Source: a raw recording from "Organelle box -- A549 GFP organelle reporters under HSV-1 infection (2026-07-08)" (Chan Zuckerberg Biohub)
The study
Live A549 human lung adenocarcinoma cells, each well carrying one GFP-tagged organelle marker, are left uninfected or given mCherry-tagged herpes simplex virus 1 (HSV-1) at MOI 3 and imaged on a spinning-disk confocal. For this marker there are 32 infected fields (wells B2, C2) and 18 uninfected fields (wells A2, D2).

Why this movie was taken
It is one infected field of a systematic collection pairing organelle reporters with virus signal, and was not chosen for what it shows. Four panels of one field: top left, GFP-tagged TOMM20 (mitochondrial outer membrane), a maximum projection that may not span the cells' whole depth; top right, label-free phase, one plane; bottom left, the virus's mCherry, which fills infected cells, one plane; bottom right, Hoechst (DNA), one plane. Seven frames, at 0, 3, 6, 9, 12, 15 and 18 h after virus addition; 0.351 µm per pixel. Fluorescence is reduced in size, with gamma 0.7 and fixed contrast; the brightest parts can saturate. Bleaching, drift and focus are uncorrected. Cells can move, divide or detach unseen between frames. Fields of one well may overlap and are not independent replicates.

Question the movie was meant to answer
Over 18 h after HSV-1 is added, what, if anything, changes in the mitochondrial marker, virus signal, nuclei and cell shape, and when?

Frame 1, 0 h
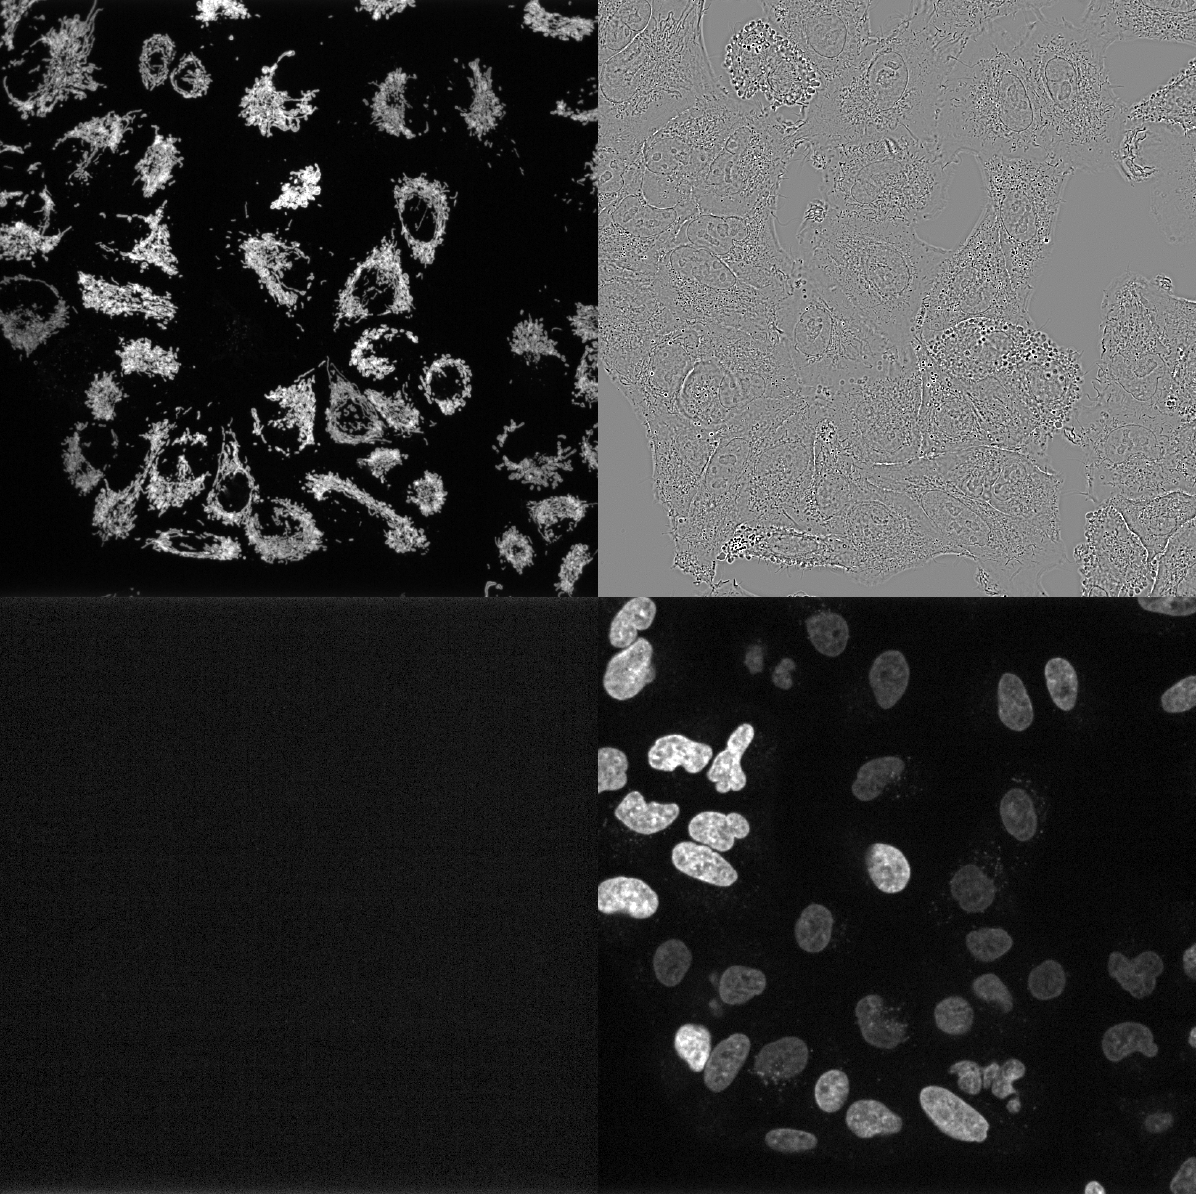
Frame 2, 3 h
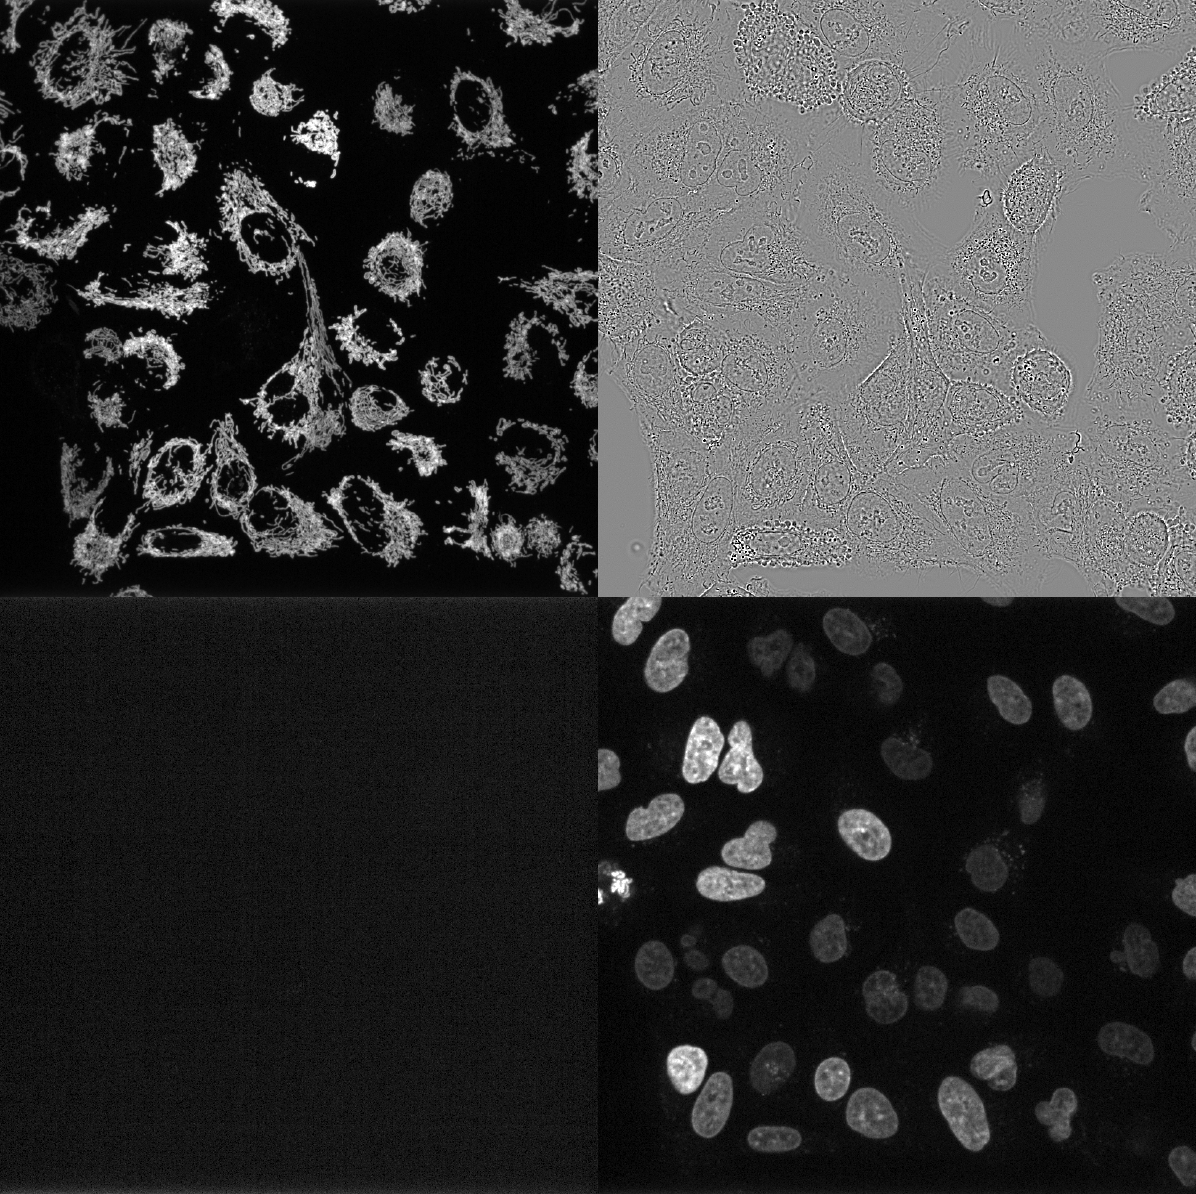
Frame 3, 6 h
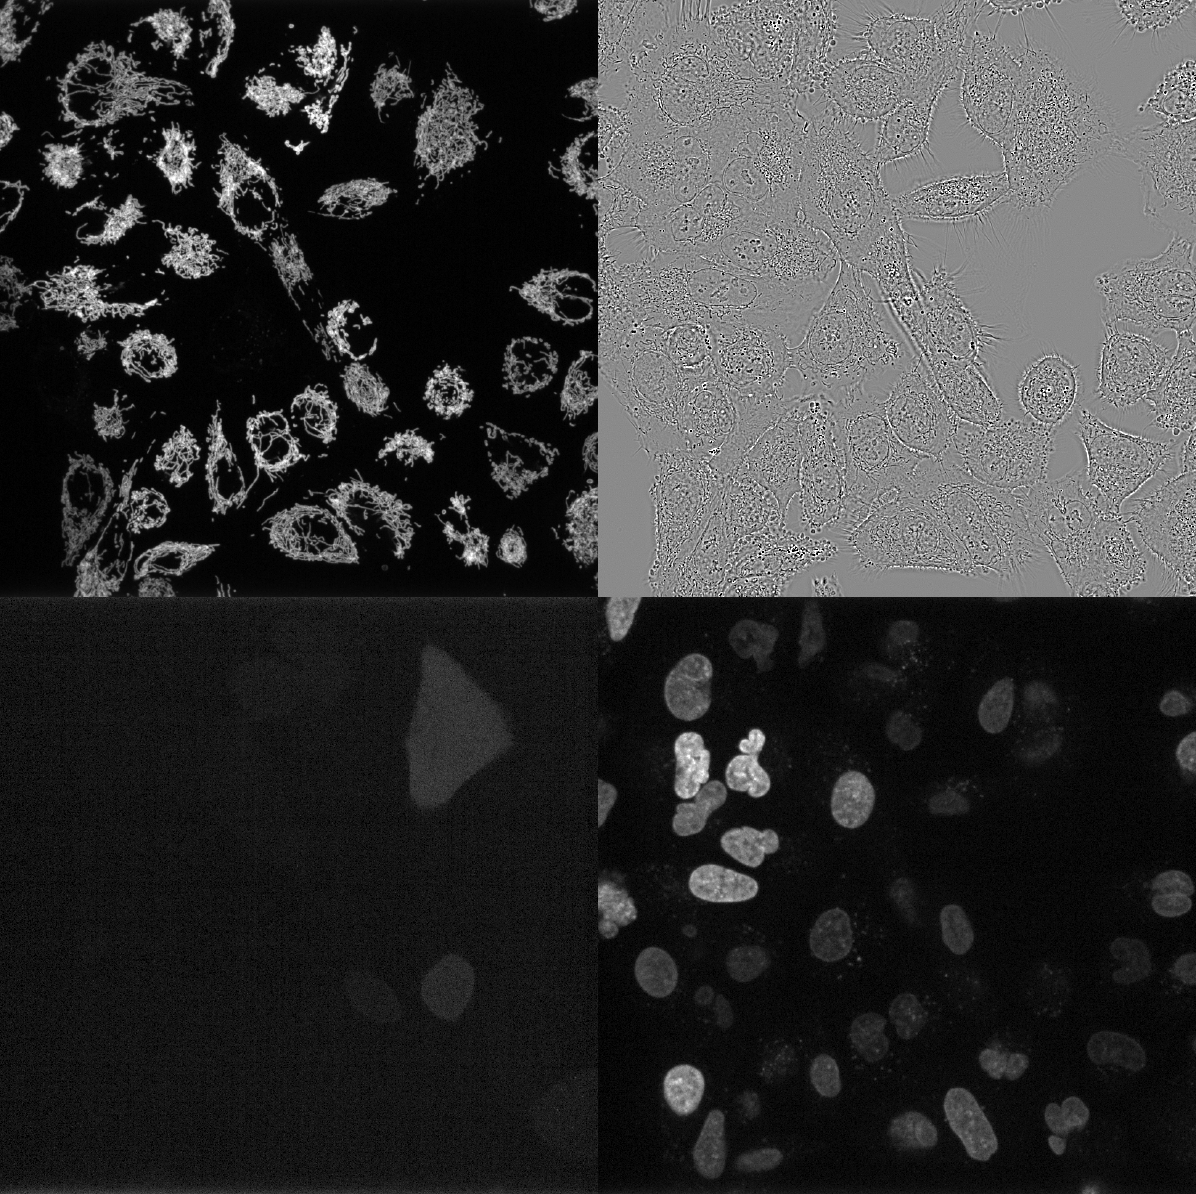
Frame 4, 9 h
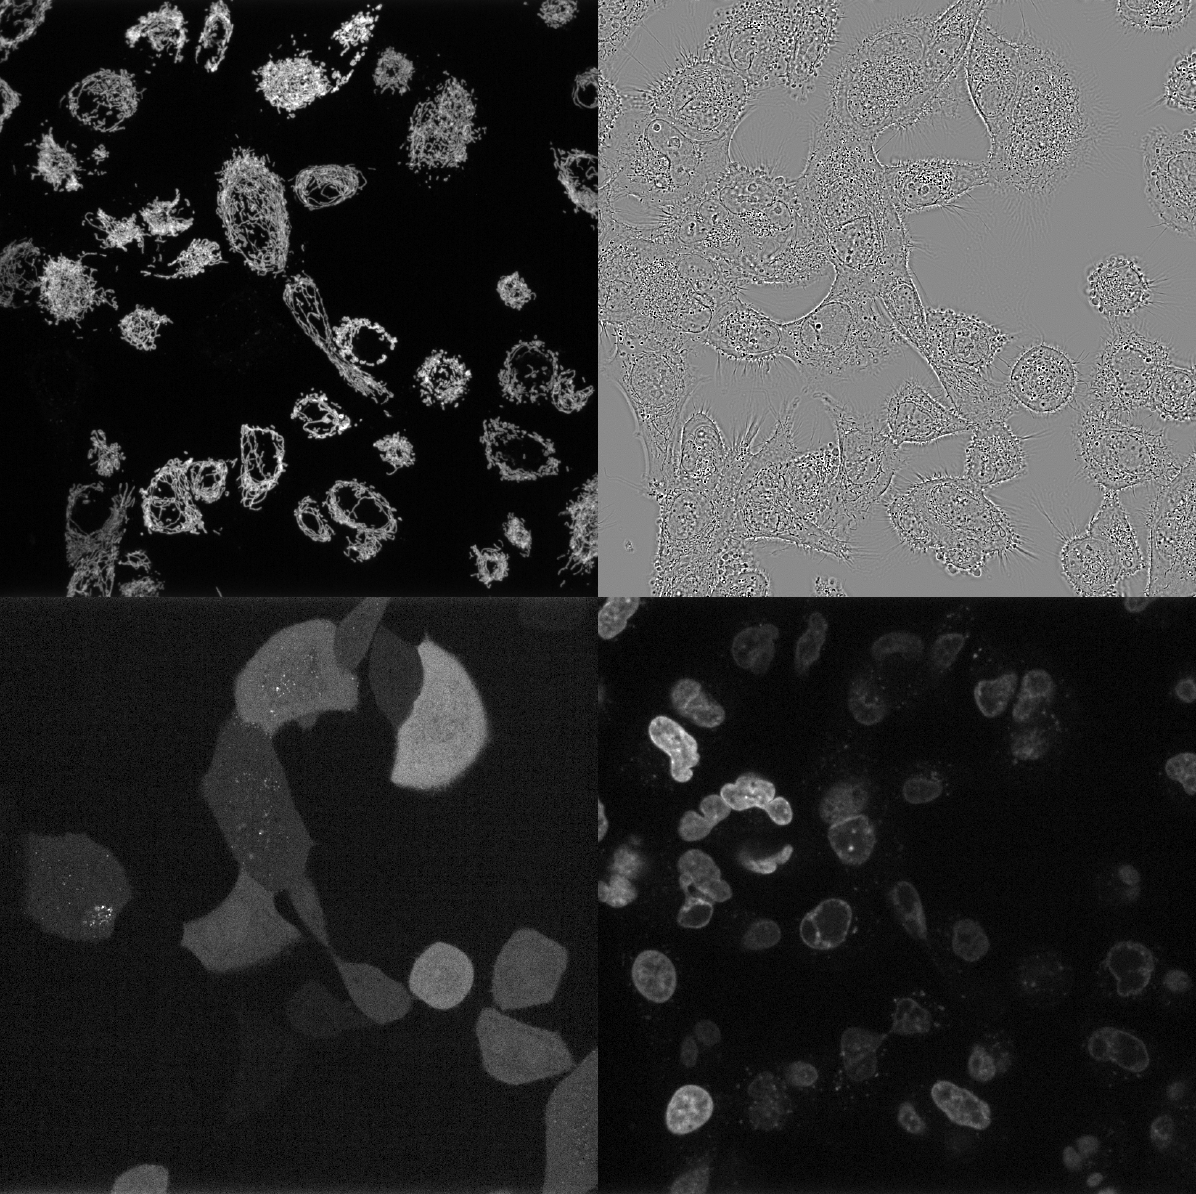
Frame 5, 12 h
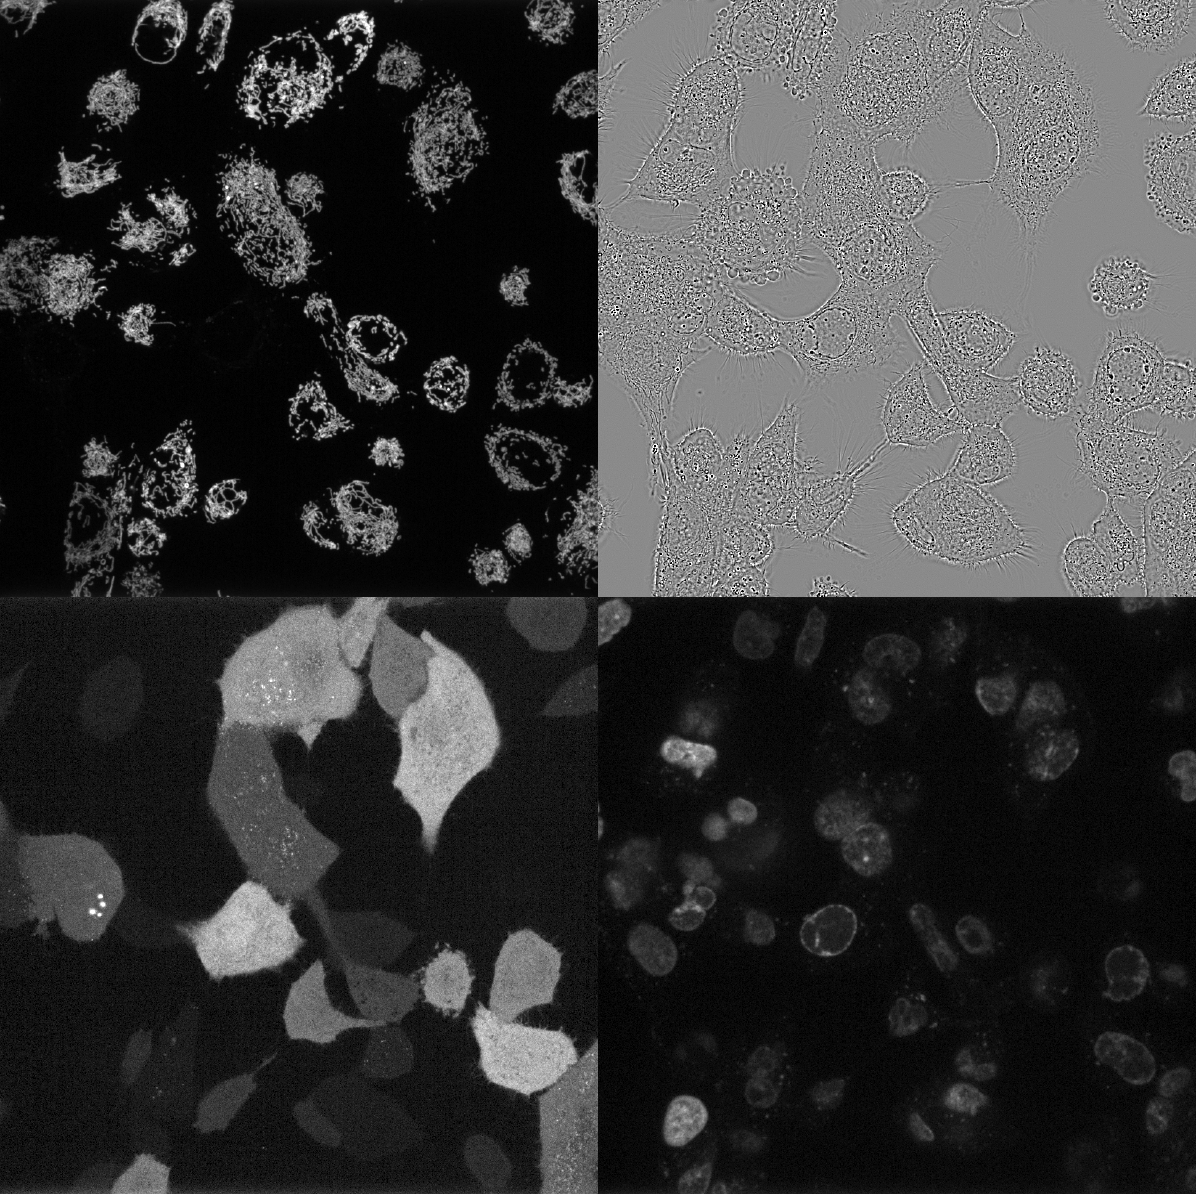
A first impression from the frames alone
Mitochondria lengthen before any viral reporter is detectable. Connected TOMM20 networks average about 13 µm at 0 h, 16 µm at 3 h and 17-18 µm at 6-9 h, yet no mCherry is detectable at 3 h. Two other infected fields lengthen and three uninfected fields do not (from the notes). The response therefore starts at entry, during reporter-silent early expression, or through signals between cells. Published work reports elongated mitochondria at 4 h, so elongation itself is not new. Its onset by 3 h, in most cells rather than a minority, is the part worth pursuing. Inhibited fission (for example DRP1 phosphorylation) and flatter spreading that makes threads easier to separate are both possible.

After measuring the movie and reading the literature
Mitochondria join up before the virus glows
In three filmed fields of lung cells given herpes virus, mitochondria looked more joined-up by 6 hours and probably by 3 hours, before the virus's red marker showed in 99 of 101 cells, while three uninfected fields showed no lasting change; the cause is untested.

Missing first: there is no evidence here of a mock inoculum, no inactivated virus, no image stacks, and only two wells per arm. Cause and mechanism are therefore untested.

Mitochondria divide and fuse constantly, and HSV-1 is known to leave them longer and more branched in several cell types. The question is when this starts relative to visible virus expression.

By eye, in two infected fields, short rods piled beside the nucleus at 0 h become longer threads, often around the nucleus, by 6-9 h; two uninfected fields mostly keep their crescents of short rods. Skeletons agree. Connected length rises from 4.7-5.1 µm to 6.2-6.5 µm by 6 h in 3 of 3 infected fields and in 0 of 3 uninfected fields. Free ends fall 14-21% by 6 h against -1 to +5%. At 3 h they fall 9-16%, but one uninfected field also falls 8% before recovering, so 3 h is probable, not firm.

By cell, 75 of 103 at 3 h and 79 of 101 at 6 h in infected fields lie below the pooled 0 h median, against 49 of 100 and 52 of 106 in controls. That does not prove that most cells changed: approximate pairs fall in 40 of 59 infected against 27 of 55 uninfected, and a shift in 40% of cells is not rejected.

The change precedes the reporter: 0 of 103 cells are mCherry-positive at 3 h and 2 of 101 at 6 h. Dark does not mean uninfected, since about 76 of 77 are bright by 18 h. Hence dark cells do not show signalling between cells.

Could processing make it? Dimming, noise, blur, thresholds, enlargement and matching for area, brightness or crowding do not remove it. Against it: adding skeleton density to the model leaves most effects non-significant, cells are somewhat larger at 3 h, GFP sharpness rises slightly in infected fields only, and a 0.7-px blur applied to the 3 h frames alone would erase most of the 3 h difference. The maximum projection can make crossing threads look joined. Isolated threads lengthen little. So the safer wording is that networks look more joined, with a possible part from spreading or depth.

The nearest paper, PMC7948757, measures TOM20 skeletons and finds larger networks at late stages in fixed fibroblasts; PMC11045090 already reports elongated mitochondria at 4 h. What is left is a live A549 time course with uninfected wells, placing the onset before this reporter. That is a modest refinement, worth a denser series with proper mock and inactivated inocula.

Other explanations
1. Inoculum, medium or well-position effect (about 20%). For: wells and virus are confounded and mock treatment of controls is not stated. Against: grows to 6 h and appears in both infected wells. Not excluded.
2. Spreading or less overlap making threads traceable (about 15% as the whole story, probable partial contributor at 3 h). For: median footprint rises at 3 h in 3 of 3 infected fields (348-394, 351-414, 411-491 µm2), but also in D2_5 (332-396); density adjustment removes about half the 3 h effect and more at 6 h. Against: enlarging 0 h images 8-15% does not lengthen networks; area- and crowding-matched effects remain.
3. Focus or projection depth (about 10%). The GFP is a maximum projection that may not span the cell: overlapping threads can look joined, and a depth change could alter ends; the stacks are unavailable. For: GFP sharpness rises 1-2% at 3 h and 3-6% at 6 h in infected fields while controls fall 0-4%, which may be cause or consequence. Against: blurring 3 h frames by 0.4 px and comparing with unblurred 0 h still leaves -7 to -15%; 0.7 px blur erases most of the 3 h gap but not the 6 h one.
4. Bleaching or saturation (under 5%): controls dim similarly without change; saturation under 0.6%.
5. Signals between cells (about 10%): inseparable, since nearly all cells turn positive.
6. Cell-cycle arrest (about 10%): cell counts diverge over 18 h, not tested at 3 h.
7. Regression from a slightly more fragmented start (about 5% as the whole story): infected cells go below uninfected ones at 3-9 h, which this cannot produce.
Rivals overlap and do not sum to one.

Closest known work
Nearest: PMC7948757 (opened). HFF cells, timestamp HSV-1, fixed 3.5-9.5 hpi, TOM20 maximum projections and skeletons; network length and junctions rise at late stages 3-4 compared with stages 1-2. Same marker and kind of measure. Differs: fixed fibroblasts, gain late; no uninfected time course found in the passages read. Discussion suggests RIG-I/MAVS-linked elongation.
PMC11045090 (opened): MEF; elongated mitochondria at 4 hpi and more at 8 hpi by X-ray tomography, although segmentation there suggested fragmentation early in infection; length by SBF-SEM increased at 8 and 12 hpi. This already places elongation near 4 h.
PMC9262197 (opened): U2OS, cryo-tomography at 9 hpi by stage; long mitochondria more frequent early and late, branching significant late; S4 caption shows elongation at 6 hpi.
PMC8609356 (opened): THP-1; fragmentation instead, contrary.
PMC9366835 (opened): contact proteomics; passages read do not report early elongation.
PMC6070287 (opened): very early vhs-dependent shutoff, lead for mechanism only. PMC13336329 (abstract only): reviews stress hyperfusion.
Left as new: a live A549 series with uninfected wells placing the change before this reporter, firm at 6 h and probable at 3 h, about an hour earlier than published elongation.

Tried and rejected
- 'Most cells shift': approximate pairs and mixture fits cannot tell all cells from about 40%. The pairs are matched by position, brightness and area only, so some are wrong. Claim dropped.
- 'Individual mitochondria lengthen': isolated threads separate weakly at 3 h and C2_12 nearly returns by 9 h. Narrowed to 'networks join up'.
- Density-adjusted model: mostly not significant; reported as against.
- Stretching 0 h frames: no elongation.
- Dimming, noise, thresholds 0.08 and 0.18, ridge scale 1.6, blur 0.4-1.0 px: same direction.
- Dark versus bright cells as a bystander test: uninformative because dark cells later turn bright.
- Projection depth: stacks not available, cannot be tested. All 50 fields: not possible with five openings.
- Measure works in reverse: the loose mask shows shortening after 9 h in infected fields (C2_12 20.5 to 10.5 µm), but the ridge mask does not (6.43 to 6.61), so the late phase is not claimed.

